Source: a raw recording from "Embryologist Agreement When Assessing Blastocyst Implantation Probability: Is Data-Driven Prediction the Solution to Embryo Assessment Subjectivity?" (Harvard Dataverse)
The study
Embryologists and a computer model graded videos of human IVF embryos for probability of implantation, and three embryologists also gave morphology scores. There are no treatment or control groups.

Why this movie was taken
The collection was made to compare such assessments; this recording was not chosen for any event and may be uneventful. It shows one living human embryo in a round culture microwell of a time-lapse incubator (EmbryoScope-type, inferred). Grey is label-free transmitted light at one focal plane, so parts of the embryo can be out of focus; the large ring is the wall of the well. There are 462 frames, about 15 min apart (slightly uneven), from 0.4 to 116.0 h on the instrument's clock: frame 100 = 25.3 h, 200 = 50.3 h, 300 = 75.3 h, 400 = 100.5 h. Clock zero is inferred to be insemination. Pixel size, insemination method and culture conditions are unknown; no treatment or stimulus is recorded. The video was compressed and shrunk, its corner labels blanked and contrast fixed, without registration. Abrupt whole-field changes of position, focus or brightness are probably from the instrument or dish handling.

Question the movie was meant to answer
What does this embryo do over the recording, when, and what in its appearance could be used to grade it?

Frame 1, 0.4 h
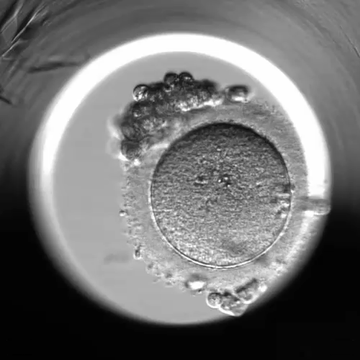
This is a single human egg at the very start of development, most likely just fertilised or being fertilised. The large cell carries the maternal mRNAs, proteins and mitochondria that must run the first divisions, until the embryo's own genome takes over, in human embryos mostly around the 4- to 8-cell stage. The zona pellucida, a glycoprotein coat, surrounds it and holds the later blastomeres together, and leftover cumulus-corona cells cling outside in two clumps. Normally sperm-triggered calcium oscillations complete meiosis II, a second polar body is released, two pronuclei form, and cleavage leads through compaction to a blastocyst by about day 5. The recording tests whether this egg follows that course, and whether its timing, symmetry and fragmentation could support a grade.

At 0.4 h the egg is one round, unbroken cell nearly filling its zona, with very little perivitelline space. Its cytoplasm is evenly granular, apart from a few refractile bodies near the centre, perhaps lipid or lipofuscin inclusions. No pronuclei are visible, as expected this early, so fertilisation cannot yet be confirmed. Irregular cortex at one side might be an injection site or an overlapping polar body; no polar body is clearly resolved. The egg being largely stripped this soon suggests ICSI, but that is a guess.

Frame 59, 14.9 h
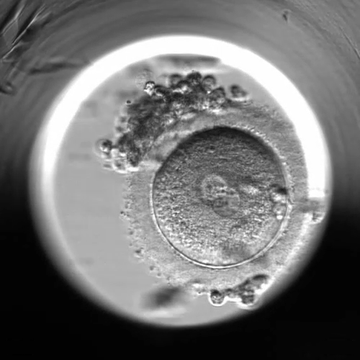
The egg has been fertilised and is now a zygote: two pronuclei lie pressed together near its centre, so the maternal and paternal genomes are probably each in their own envelope. By 3.7 h a narrow gap opens between the cell and the zona beside the irregular patch, about when the second polar body is usually released (near 4 h into culture in ICSI zygotes, PMC11989818), although the body itself is not resolved. A pale, rounded zone then forms just beneath the cortex there and is clear by 5.2 h. A small nucleus first shows near the centre at about 6.2 h; a second is recognisable beside it by 9-10 h, and both then become clearer and larger. In other human zygotes, the sperm aster's microtubules and dynein draw the female pronucleus inward from beside the second polar body; the pale zone could be its starting point, or a fertilisation cone.

The irregular cortex noted earlier now reads better as the polar-body region, since small round bodies lie there in a slightly widened perivitelline space; their number is unclear. The zygote has shrunk by only 2-3% in diameter. DNA replication is probably under way, but is invisible here. Two closely apposed pronuclei by 14.9 h are a favourable sign of normal fertilisation.

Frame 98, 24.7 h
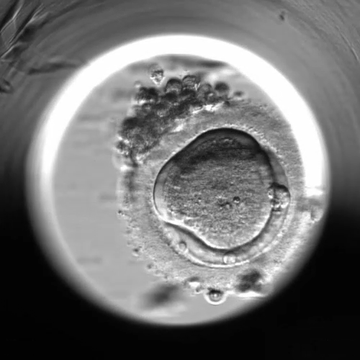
The zygote has left interphase and entered its first mitosis, and is now probably attempting its first cleavage. The pronuclei stay pressed together, with dark nucleolar precursor bodies, and are still distinct at 20.2 h. They are barely traceable at 20.5 h and gone by 20.7 h. This fits CDK1-driven breakdown of both envelopes within half an hour, which lets the parental chromosomes meet on a spindle, itself invisible here. The cytoplasm then looks uniform and the outline stays round until 23.0 h. At 23.2 h the cell abruptly changes shape and draws away from the zona beside the polar-body region. This is about 2.6 h after pronuclear fading, close to the usual interval to first cleavage (roughly 2.6-3.1 h, PMC11989818), so cytokinesis probably starts on time.

It does not finish. By 24.7 h the cell is lobed, with a deep indentation at one side and a shallower one roughly opposite, and the perivitelline space is much wider. An actomyosin furrow could cause this, but general cortical contraction could too; two separate blastomeres are not yet resolved. Clear margins suggest that organelles have withdrawn from the cortex. Small round bodies now in the perivitelline space may be early fragments. Pronuclear fading within a usual time range favours this embryo; the slow, uneven contraction is a caution.

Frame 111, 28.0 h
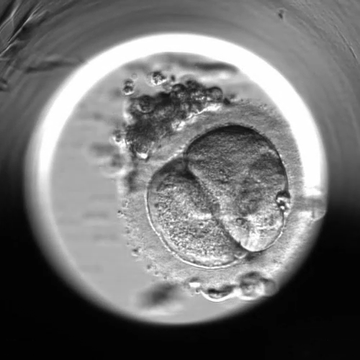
The zygote has at last cleaved, most likely into two main cells: one furrow holds, while a second opens and then fades. Its cortex first contracts erratically: the indentations shift by 25.2 h, and by 25.7 h a deep notch flanked by blebs has opened on the side opposite the polar-body region. By 26.5 h two furrows run inward from this blebbing zone, and by 27.2 h they mark out three territories. From 27.5 h the boundary between two of these blurs. At 28.0 h one blastomere is clear, and the other half is a single large mass crossed only by a faint line, so a regressing furrow is likelier than a third full cell, though overlap could hide one.

A tripolar spindle, often traced in human zygotes to extra or split centrosomes, could direct RhoA-driven actomyosin rings to more than one plane and missegregate chromosomes. A cortex contracting with poor spindle control could look the same; the spindle is not visible here. The blebs, probably cortex briefly detached from its membrane, are no longer visible by 27.5 h, either resorbed or hidden. Stable furrows came about six hours after pronuclear fading, against the usual two to three, although the cortex had begun to deform on time. Furrow placement and completion are therefore the weak step. Erratic furrowing, with a brief three-way pattern, would lower the grade.

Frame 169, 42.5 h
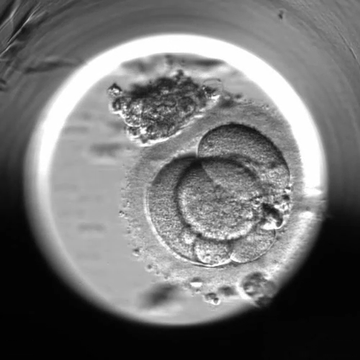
The embryo has divided again, but only one of its two main cells clearly succeeds. Two large cells and one small body are resolved at 30.5 and 32.7 h, so the first cleavage made two main cells plus a small third cell or large fragment. By 33.2 h the larger cell beside the polar-body region has been replaced by a central and a peripheral cell, most likely its daughters. This comes only about 6.5 h after the first stable furrows, against 11-12 h or more in other human embryos (PMC5081708), so DNA replication may have been cut short, or a delayed first cleavage may have eaten into the interval.

Its partner tries almost at once and seems to fail. From 33.5 to 34.0 h a deep notch cuts into its flank, with clear, bleb-like lobes around it and the cell pulled off the zona. By 34.3 h the outline is smooth again, and by 34.5 h several small rounded bodies, possibly anucleate, lie beside it. A furrow that regresses in this way would leave both sets of chromosomes in one cell; a hidden daughter is possible. Such failed or reversed cleavage is common: it was seen in about a quarter of biopsied blastocysts, with euploidy unaffected but quality lower (PMC9356443).

Little changes from about 36 h to 42.5 h, when three large blastomeres, smaller bodies and fragments remain. Unevenness, fragmentation and failed cleavage all lower the grade.

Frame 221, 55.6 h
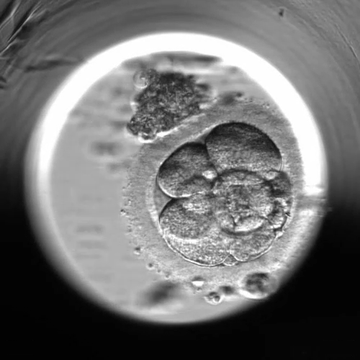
The embryo has gone through a nearly synchronous burst of divisions and then paused, probably in interphase, at roughly the stage when its own genome becomes active. The peripheral blastomere divides first: by 44.5 h a smaller, rounded cell occupies its place, with another beside it toward the polar-body region. At 45.0 h the central cell elongates and narrows at its middle, and by 45.3 h it is two separate cells of similar size, about 12 h after it was formed, a normal cycle. At 46.3 h a deep cleft opens in the flank of the remaining large cell, most likely its division. That is about 12 h after its failed furrow, so it was cycling in step with the others; its lag came from lost cytokinesis rather than a slow cell cycle. If both chromosome sets shared this cleavage, its daughters may be abnormal in chromosome content.

These three divisions would give six sizeable cells, of which at least five are resolved; overlap and fragments prevent an exact count. From 49.0 h the arrangement hardly changes. Neighbours meet along flatter, broader contacts, probably through cadherin adhesion, but their outlines stay distinct, so this is not compaction. The central cell looks coarser and crossed by lines, perhaps overlapping membranes or fragments.

Dividing within about 2 h of one another is favourable; unequal cells and persistent fragments still lower the grade.

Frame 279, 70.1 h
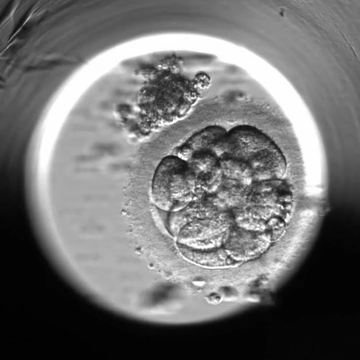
The embryo has left its pause and entered another round of cleavage, its blastomeres dividing one after another rather than together. Nothing changes through 60.3 h. At 62.8 h the largest outer blastomere narrows and a small cell or bleb stands beside it. By 65.3 h that body is gone and the broad outline has returned, so this may be a regressed furrow, or a daughter that slipped out of focus.

By 65.3 h the blastomere on the far side of the deep cleft shows a second, overlapping oval outline, probably its daughters. By 67.6 h the central cell has given way to smaller bodies, and by 70.1 h the near-side blastomere has too, with small bodies between them that may be fragments.

Roughly eight or more cells are now likely, near the usual day-3 number, and probably running on embryonic transcripts. Boundaries remain distinct, so compaction has not begun. Continued division is favourable; size inequality and possible new fragments are not.

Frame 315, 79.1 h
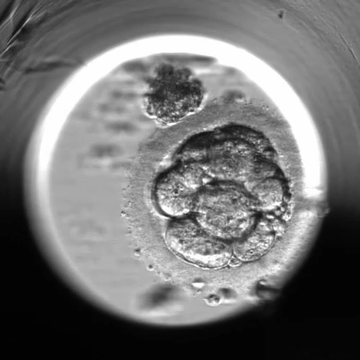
The embryo has mostly shifted from dividing to rearranging, and its blastomeres are probably beginning to compact, unevenly. On the side facing the cumulus clump, the notch between two outer cells is still deep at 73.1 h, shallows from 74.6 h and is almost smoothed over by 79.1 h, where their separate margins are hard to follow. In other human embryos, actomyosin tension at the outer cortex, with E-cadherin adhesion, pulls cells together this way, around 80 to 90 h, so the timing would be acceptable.

The opposite half stays lobed, with open clefts. There, the overlapping outlines seen at 70.1 h gradually separate, and by 77.6 h a large rounded cell lies centrally, ringed by neighbours. It may be internalising, or simply overlie them; its size suggests it has lagged in division. No clear furrow is seen, but hidden divisions are possible.

Fragments persist at the margin. Beginning compaction favours the embryo; incomplete participation and unequal cells do not. The cumulus clump outside tightens, probably by its own cell contraction.

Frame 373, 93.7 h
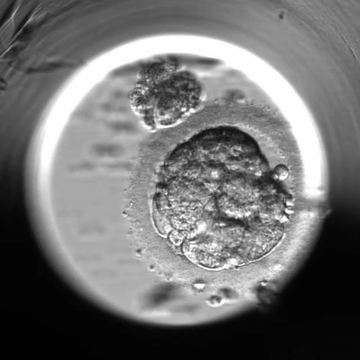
The embryo has completed another burst of cleavage and is now compacting into a morula. The cell on the side away from the polar bodies is replaced by two by 81.6 h, and by 83.9 h smaller, rounded cells with deep notches fill much of the embryo. The smoothing reported at 79.1 h was therefore at most a transient early compaction, probably undone as cells rounded for mitosis.

By 86.4 h the half facing the cumulus clump is smooth again, while the opposite half stays lobed through 91.2 h. By 93.7 h most internal boundaries are blurred and the mass has pulled away from the zona beside the polar-body region, consistent with cortical actomyosin tension and E-cadherin adhesion.

A crescent-shaped cell and several small bodies remain outside the mass. Elsewhere, such exclusion is linked to irregular cleavage and may remove aneuploid cells; some may be anucleate fragments. Compaction at an acceptable time raises the grade; incomplete inclusion tempers it. No blastocoel is visible.

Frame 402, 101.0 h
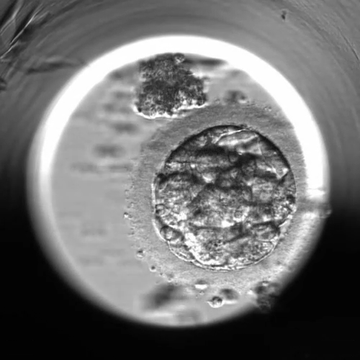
The embryo has probably begun to cavitate, passing from morula to early blastocyst. The gap beside the polar-body region closes by 94.9 h, and from 96.2 to 97.2 h rounded cells with distinct borders reappear around a central cell. The compaction reported at 93.7 h therefore partly loosened, perhaps because cells rounded to divide, though no furrow is clear.

From 98.4 h, clear patches appear beneath the outer layer facing the cumulus clump; by 101.0 h an angular, pale space lies there, bounded by thin lines. In other embryos, trophectoderm Na⁺/K⁺-ATPase draws in water behind tight junctions, and small pockets merge into a blastocoel. Vacuoles or stretched cells could look similar.

The outline becomes smooth and nearly fills the zona, as expected if outer cells are flattening into an epithelium. Excluded cells or fragments remain squeezed at the margin. Cavitation near 100 h is reasonably timed and raises the grade; inner cell mass and trophectoderm cannot yet be scored.

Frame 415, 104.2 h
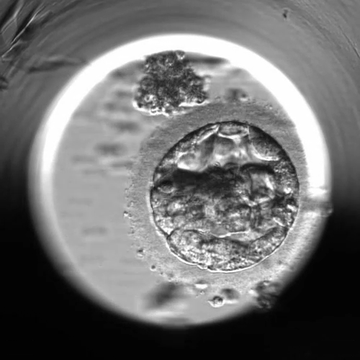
The embryo is now an early blastocyst, with its outer cells pumping fluid inward fast enough to enlarge the cavity. The pale space facing the cumulus clump is joined by a second pocket at 102.0 h, and by 103.2 h it spans much of the embryo's width, making a vacuole or stretched cell less likely than a true blastocoel. Its roof is now thin, lens-shaped cells, as expected of trophectoderm stretched over fluid behind tight junctions.

Another clear gap, on the side away from the clump, is widest around 102.7 h and then narrows, perhaps draining into the main cavity or leaving focus. Rounded inner cells stand out at 102.7 h, then blur into a dense mass along the cavity floor; this may include the future inner cell mass, but is not yet a discrete cluster.

The embryo's diameter grows by roughly 4%, consistent with rising cavity pressure. Coarse cells opposite the cavity may be thick trophectoderm or excluded cells. Sustained cavitation raises the grade.

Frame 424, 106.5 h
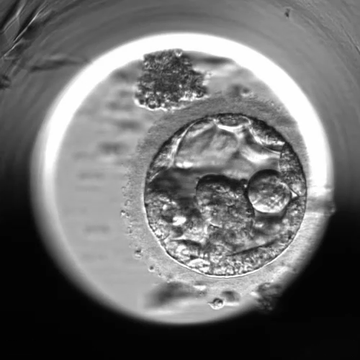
The blastocyst is expanding quickly, and the fluid is separating its inner cells from the wall. Its diameter rises by about 8-10%, roughly a quarter to a third more volume, and the surrounding zona looks slightly thinner. This fits sustained trophectoderm ion pumping, with water following and tight junctions holding the pressure.

From 104.7 h, clear space spreads down beside the dense mass; by 106.2 h it also lies beneath the rounded body next to it. The mass now projects into the cavity as a rounded, granular cluster, probably the forming inner cell mass, though part of it may be overlying cells. The coarse cells opposite the cavity roof become a thinner layer, so at least some were probably thick trophectoderm rather than excluded cells.

The neighbouring body becomes a smooth sphere that persists, making brief mitotic rounding less likely; it may be a large, poorly integrated blastomere or a fluid-filled vacuole. Expansion raises the grade; this sphere tempers it.

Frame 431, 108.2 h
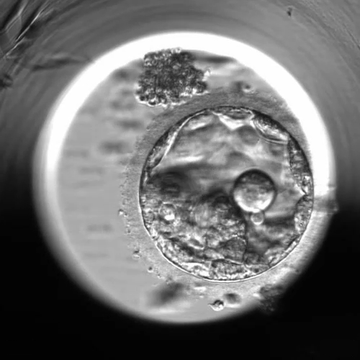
The blastocyst is still filling, and the fluid is detaching the sphere from the wall. The embryo widens by another 7% or so, roughly a fifth to a quarter more volume in under two hours, so the trophectoderm is pumping and its junctions are holding. Its cells are stretched into a thinner layer, with pointed ridges probably marking where neighbours meet.

At 106.5 h the sphere nearly touches the side wall; by 107.2 h fluid separates them, and it then moves further inward, staying against the inner mass. Its size hardly changes, making a swelling vacuole less likely than a rounded, poorly integrated cell or large fragment. A small clear vesicle overlaps its underside at 107.0 h and protrudes by 107.7 h, perhaps a bleb, which might signal a dying cell, or a neighbouring fragment carried into view.

The inner mass settles toward the floor and its outline blurs by 108.0 h, through flattening or lost focus. Expansion favours the embryo; the inner cell mass remains hard to score.

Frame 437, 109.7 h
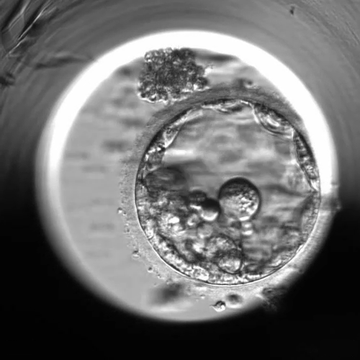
The trophectoderm is still pumping fluid inward, while the inner mass loosens at its surface and sheds or exposes small round bodies. The embryo widens by another 6% or so, roughly a fifth more volume in 1.5 h, so its junctions are holding. The roof stays thin, with lens-shaped cells bulging between stretched stretches.

The sphere keeps its size and sits deeper against the inner mass. From 108.7 h its contents look coarsely granular, which suits a whole cell or large fragment better than a fluid vacuole; degeneration is possible, but a focal shift could also reveal granules.

From 109.2 h smooth, refractile droplets emerge along the inner mass's cavity-facing edge, and by 109.7 h several stand between it and the sphere. They are probably blebs or fragments, perhaps from dying cells; apoptosis is common in human blastocysts, but unproven here. Expansion favours the embryo; a loose, debris-laden inner cell mass would lower its grade.

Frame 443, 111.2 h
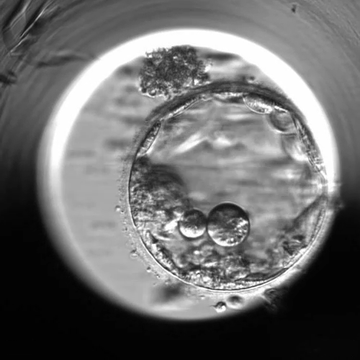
The blastocyst is still expanding, and its zona is now visibly stretching: the embryo widens by another 7% or so, roughly a fifth more volume in 1.5 h, while the zona beside the inner mass thins by perhaps a third. Trophectoderm pumping and tight junctions therefore continue to hold pressure without a collapse.

The droplets at the inner mass's edge are replaced by 110.0 h by one smaller sphere touching the large one. They may have coalesced or shifted out of focus. The smaller sphere looks granular by 111.0 h, so it too is probably a cell or cytoplasmic fragment. The pair stays joined and, mainly after 110.5 h, sinks toward the floor, suggesting mutual adhesion but only loose attachment to the inner mass.

A rounded dome remains against the side wall, the likeliest inner cell mass, but it is blurred. In the roof, a lens-shaped cell is joined by a rounder neighbour by 111.2 h, possibly through division. Expansion favours the embryo; the unincorporated spheres do not.

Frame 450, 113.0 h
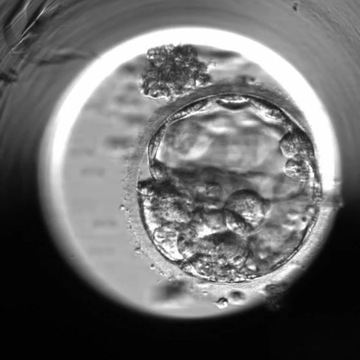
The blastocyst has abruptly lost part of its fluid in a spontaneous collapse, and it does so while a wall cell is rounding up. Expansion had slowed to a few percent by 112.0 h and stalled by 112.7 h; then, within about 15 min, the embryo shrinks by roughly 10% in diameter, or about a quarter of its volume. That is too fast for paused ion pumping alone, so the trophectoderm's seal probably gave way briefly, with actomyosin contraction and zona recoil helping expel fluid. In the wall opposite the inner mass, one flat cell thickens from 112.2 h and bulges as a lens into the cavity by 112.7 h; at 113.0 h two rounded cells stand there. This fits a mitosis that loosened local junctions, but no furrow is seen, and falling tension also rounds wall cells, so neither the division nor the leak site is proven. The zona thickens, the wall draws away from it beside the inner mass, and inner cells and spheres crowd into the smaller cavity.

Before this, the large sphere extends a bleb at 111.7 h, prominent at 112.2 h and mostly withdrawn by 112.5 h. This suggests an active cortex, so a cell is likelier than inert debris, though apoptosis remains possible.

The collapse is partial, below the 50% volume loss required in one study (PMC6993169). Pooled studies link collapse to lower pregnancy rates, not clearly to fewer live births (PMC10546075); re-expansion would show that the epithelium can reseal.

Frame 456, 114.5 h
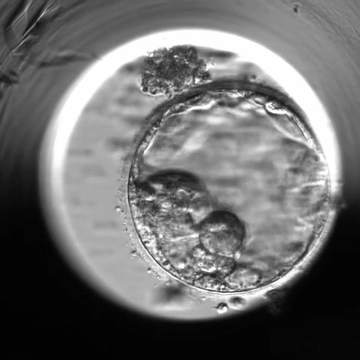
The blastocyst has resealed and is refilling: the trophectoderm has restored its barrier, and ion pumping is drawing water back in. The gap beside the inner mass closes by 113.2 h, and the embryo then widens steadily, by about 9% overall or roughly 30% in volume, regaining most or all of its pre-collapse size within 1.5 h. Such quick recovery supports a brief local leak rather than lasting epithelial damage. The zona thins again, and the two rounded cells in the wall opposite the inner mass flatten or leave focus by 114.0 h.

Returning fluid also separates the crowded inner cells. From 113.7 h the mass on the side wall stands out as a smooth-edged dome, strengthening its case as the inner cell mass, though small bodies still overlap it. The sphere parts from it and sinks toward the floor. A thin strand runs from the sphere toward the wall from 114.0 h, possibly a stretched adhesion or a cell edge.

Re-expansion favours the embryo; the unincorporated sphere still lowers its grade.

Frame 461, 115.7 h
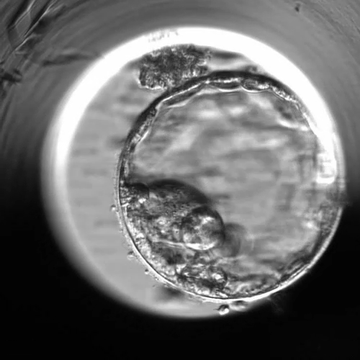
The blastocyst has more than recovered from its collapse. Its diameter grows by a further 7-10%, roughly a quarter to a third more volume in 1.2 h, and the zona thins further. Sustained trophectoderm ion pumping behind resealed tight junctions explains this, with no new leak visible.

In the roof, a cell rounds and bulges into the cavity at 114.7 h. Two stacked bodies lie there at 115.0-115.2 h, and by 115.7 h only flattened, lens-shaped cells remain. This timing fits mitotic rounding, division and re-spreading, but no furrow is clear and a body leaving focus is possible. If it is mitosis, the epithelium kept its seal through it.

Droplets between inner mass and sphere disappear by 115.5 h, and the sphere then overlaps the mass again, so the parting noted at 114.5 h was temporary. The strand persists, making a tether plausible.

An expanded cavity and dome-like inner mass favour the embryo; unincorporated material remains its main weakness.

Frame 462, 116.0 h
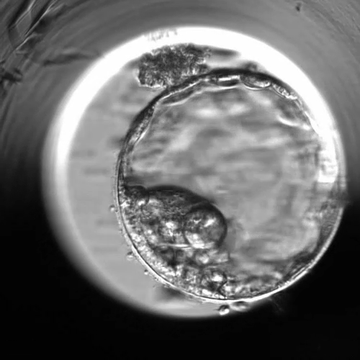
The blastocyst stays expanded and sealed to the end of the recording. It widens by only about 1% in this last interval, too little to tell continued pumping from a plateau, but there is no second collapse. The trophectoderm remains a thin roof of lens-shaped cells inside a thin, intact zona, and no hatching is seen.

The inner mass changes more: its dome lies slightly lower, and its edge now runs almost continuously over the sphere, which keeps its size. The two may be adhering more closely, but overlap could look the same. A faint rounded body beside the sphere is no longer visible, probably hidden or out of focus. The strand persists, with small rounded bodies below it.

Reaching an expanded blastocyst by 116 h and recovering from collapse favour this embryo. Erratic first cleavage, asynchrony, fragmentation and a debris-laden inner cell mass count against it. Neither chromosome content nor implantation can be read from these images.

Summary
A human zygote uses maternal stores to begin cleavage, later relies on its own genome, and finally builds an epithelium that pumps fluid. Here a first pronucleus shows at about 6.2 h, two abut by 10.2 h, and both are gone by 20.7 h. The cortex begins to deform on time at 23.2 h but contracts erratically, and furrows from about 26.5 h briefly mark three territories before settling into two main cells plus a smaller cell or large fragment. At 33-34 h one main cell divides, while its partner opens a deep furrow that appears to regress, and fragments appear beside it. All three large cells then divide within about 2 h (44.5-46.3 h). Further, less synchronous bursts follow near 62-70 and 81-84 h. An early smoothing near 79 h is undone. Compaction is clearest at 93.7 h, leaves some material outside, and partly loosens by 97 h.

Clear pockets appear from 98.4 h and become a cavity by about 103 h, presumably through trophectoderm ion transport behind tight junctions. From 101.0 to 116.0 h the diameter grows about 1.6-fold, roughly fourfold in volume, while the zona thins. A partial collapse at 112.7-113.0 h, coinciding with rounding of a wall cell, is reversed by about 114.5 h. The embryo ends as an expanded, unhatched blastocyst with a side-wall inner mass and an associated sphere.

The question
The movie answers what the embryo does and when clearly for the main stages, but the grade only partly. In its favour are two pronuclei (14.9 h), continued cleavage with one well-synchronised round (44.5-46.3 h), cavitation by about 101-103 h, a large cavity with thin zona (116.0 h), and recovery from collapse (113.0-114.5 h). Against it are uneven, slow first furrowing (23.2-28.0 h), a probable failed cleavage (33.5-34.3 h), unequal cells and fragments (55.6 h), incomplete compaction (93.7 h), and unincorporated spheres (111.2 h). Expansion resembles Gardner grade 4. Inner-mass and trophectoderm grades stay provisional, because one focal plane hides cell numbers and overlap. Implantation outcome and chromosome content are not shown, so the movie cannot test any prediction.

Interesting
1. The embryo forms a blastocyst despite two troubled cleavages: an erratic, possibly multipolar first one and a furrow that seems to regress in one cell at the second. Cytokinesis, more than the timing of mitosis, looks faulty, since the cortex deforms on time and the failed cell later divides in step with its neighbours. Abnormal cells may have been excluded or outcompeted. In other embryos, most cells excluded from blastocysts that gave a result had lost chromosomes, as after tripolar mitosis (PMC5575028). The irregular furrowing is fairly certain; a tripolar spindle, a cell with doubled chromosomes and any correction are guesses. Imaging spindles and chromosomes live in donated research embryos, then sequencing single cells from inner mass, trophectoderm and excluded material, would test this.

2. A granular sphere separates from the wall (106.5-107.2 h), blebs (111.7-112.5 h) and finally overlaps the inner mass (116.0 h). It could be an excluded blastomere, a dying cell or an anucleate fragment; I moderately favour a cell. DNA, caspase and lineage staining (NANOG, GATA3), with optical sections, would identify it and show whether it adheres.

3. The blastocyst loses about a quarter of its volume within 15 min, then refills in about 1.5 h. A wall cell rounds up in the half hour before, and two rounded cells stand in its place at the collapse, so a junctional leak at a dividing cell is a plausible cause, with its site still unproven. Faster imaging with chromosome and junction markers and a fluorescent tracer, with and without Na⁺/K⁺-ATPase or myosin inhibition, would separate leak, pumping and contraction.

